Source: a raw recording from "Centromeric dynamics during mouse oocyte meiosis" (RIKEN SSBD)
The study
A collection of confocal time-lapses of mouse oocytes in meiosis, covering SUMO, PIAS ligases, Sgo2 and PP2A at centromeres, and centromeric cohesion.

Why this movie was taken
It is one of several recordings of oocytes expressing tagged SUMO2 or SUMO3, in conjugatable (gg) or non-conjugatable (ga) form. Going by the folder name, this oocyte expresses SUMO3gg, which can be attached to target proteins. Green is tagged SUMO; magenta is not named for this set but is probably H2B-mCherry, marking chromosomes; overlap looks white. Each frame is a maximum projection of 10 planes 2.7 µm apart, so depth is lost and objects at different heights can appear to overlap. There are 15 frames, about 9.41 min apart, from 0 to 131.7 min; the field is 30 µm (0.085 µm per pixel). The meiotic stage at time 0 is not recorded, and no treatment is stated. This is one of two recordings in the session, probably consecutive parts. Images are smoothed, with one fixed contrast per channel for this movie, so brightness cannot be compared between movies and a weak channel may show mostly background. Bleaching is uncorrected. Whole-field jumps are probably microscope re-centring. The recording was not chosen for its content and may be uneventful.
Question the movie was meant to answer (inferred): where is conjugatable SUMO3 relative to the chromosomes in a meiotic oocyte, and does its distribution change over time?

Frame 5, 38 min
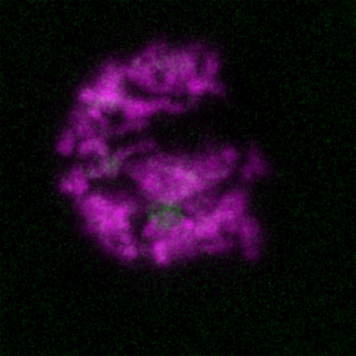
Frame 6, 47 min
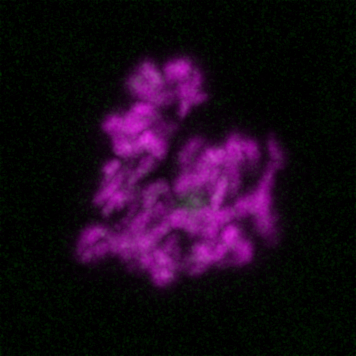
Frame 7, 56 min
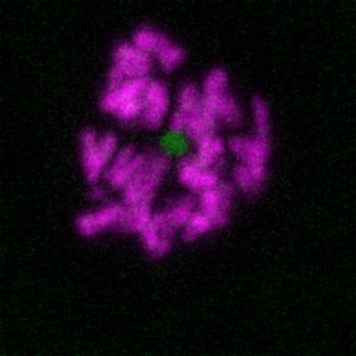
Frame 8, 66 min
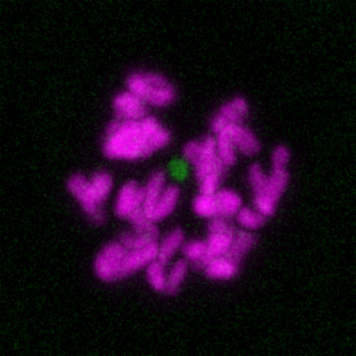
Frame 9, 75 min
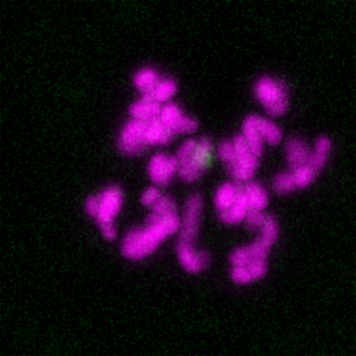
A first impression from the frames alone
A compact SUMO3 body survives envelope breakdown and shrinks steadily instead of dispersing. Seen: a hazy patch about 3 µm wide at 38 min is followed by a sharp round H2B-free body of about 2 µm at 56 min, which shrinks to below 1 µm by 132 min and remains distinct after chromosomal SUMO3 has faded. Its brightness fluctuates while its size falls. Inference: a dense conjugate-rich condensate or nucleolar remnant may lose material from its surface, with SUMO chains or SUMO-binding proteins helping it resist dissolution. The notes report that a non-conjugatable oocyte loses its patch within about 20 min, which fits a role for conjugation but rests on few cells.

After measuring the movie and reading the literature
One shrinking SUMO body after oocyte nucleus breakdown
In three of three mouse egg cells that could be followed, one main body rich in tagged, attachable SUMO2 or SUMO3 sat among the chromosomes after the nucleus broke down and shrank for over an hour; in the only egg cell examined with SUMO that cannot be attached to proteins, just a brief patch was seen.

What cannot be tested comes first. There is no nucleolar marker, endogenous SUMO stain, FRAP or 3D stack, and only one non-conjugatable oocyte was examined. The identity of the body and the role of conjugation are therefore inference.

What is seen is clear. When this oocyte's nuclear envelope breaks, one main SUMO3 body remains among the chromosomes. It is hazy at 38-47 min, sharp and H2B-low at 56 min, and its fitted width falls from 1.55 µm to 0.59 µm at 132 min, about 13 nm/min. In the second recording of this oocyte it is last detected in frame 5.

It is present in 3 of 3 evaluable conjugatable oocytes: this one, a second SUMO3gg and one SUMO2gg, shrinking at 10-13 nm/min. A fourth drifted out of view. The record is not perfectly clean: two foci in one L17 frame, a small second dot in L23, a plateau in L17, and chromosome signal over the spot in many frames of the repeats.

Images are maximum projections of planes 2.7 µm apart. This can cause flicker, overlap with chromosomes and wrong single widths, but not readily a steady fall in three oocytes. Bleaching cannot narrow the spot, though it may add to the fall in intensity. My amplitude-width test was partly circular and is withdrawn.

In 1 of 1 SUMO3ga oocyte there was only a one-frame patch, itself H2B-rich. Added spots of full size and amplitude were always found there; at a quarter amplitude many were missed. So a comparable body was absent, but contrast is set per movie, and loss of label cannot be told from loss of the body.

'Survives breakdown' is not shown. Bodies before breakdown could not be followed through it, and the lasting one appears at or beside the collapsed nucleolar rim. A nucleolar remnant is the best reading, about 50%; a surviving nuclear body or an overexpression condensate remain open. That chromosomal SUMO fades faster (half-times 13 and 35 min) was measured in one oocyte.

The source paper was not found. The nearest opened paper, PMC9194678, shows endogenous SUMO in growing-oocyte nucleoli and around chromosomes after resumption, in fixed cells. What is left as new is the live, measured shrinkage of one main body. Decisive tests: fibrillarin or nucleophosmin with endogenous SUMO2/3 one to two hours after breakdown, and a nucleolar marker live in more gg and ga oocytes.

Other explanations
1. Surviving pre-existing SUMO nuclear body (PML-client, speckle), about 25%. For: bright bodies before breakdown in 3 of 3 gg oocytes, and foci in the breakdown frame of two. Against: several before, one main body after; position by the nucleolar site; no trace through 9.4-min steps.
2. Condensate or aggregate of overexpressed tagged SUMO, about 17%. For: only exogenous SUMO was imaged. Against: regular dissolution in three oocytes; not seen in the one ga oocyte. Not excluded.
3. Projection, defocus, bleaching or scaling produces the shrinkage, about 3%. Coarse planes can make flicker and wrong single widths; they do not readily make a steady fall in three oocytes.
4. Chromosome, kinetochore or spindle-pole structure, about 5%. One main body, H2B-low when not overlapped, vanishes; no spindle marker.
These exclude one another. Separately, label leaving an unchanged body in ga is about as likely as true stabilisation by conjugation.

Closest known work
Nearest opened: PMC9194678. Same: endogenous SUMO2/3 with PML clients as dots in the nucleolus of growing mouse oocytes, SUMO on the heterochromatin rim and gathering around chromosomes after resumption. Differs: fixed cells; no body followed after breakdown in the passages read. Left as new: a single main tagged-SUMO2/3 body measured shrinking in live prometaphase I.
PMC8082495 (opened in part): fibrillarin-GFP fills the nucleolus with a few bright dots in SN oocytes; no remnant after breakdown in the passages read.
PMC4616058 (opened in part): SENP3 around chromosomes after GVBD, its loss lowers SUMO2/3 conjugates; no such body in the passages read.
PMC8138125 (opened in part): review of SUMO in condensates; concept only.
PMC4016838 (abstract only): live chromatin in mouse oocyte resumption, no SUMO.
PMC3322456 (ID read from a run-together reference): not in the open collection.

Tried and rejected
Automatic tracking in frame 5 picked chromosomal SUMO at (106,97) and was redone with a seed. The same tracker picked H2B-rich foci in L17 frames 5-6 (732, 892) and in L23 frame 7 (690), so those frames are left out of the trends. Fits from frame 6 of gg_1_L13 are noise. Intensity did not scale as diameter cubed (exponents 1.3-1.6); maximum projection makes this uninformative. The amplitude-width residual test is withdrawn as evidence, being partly circular. A link to one pre-breakdown body failed. L14 gave no usable late frames. ga_1_L9 and SUMO2gg L21 were not opened (limit of five), so the ga count stays at one.

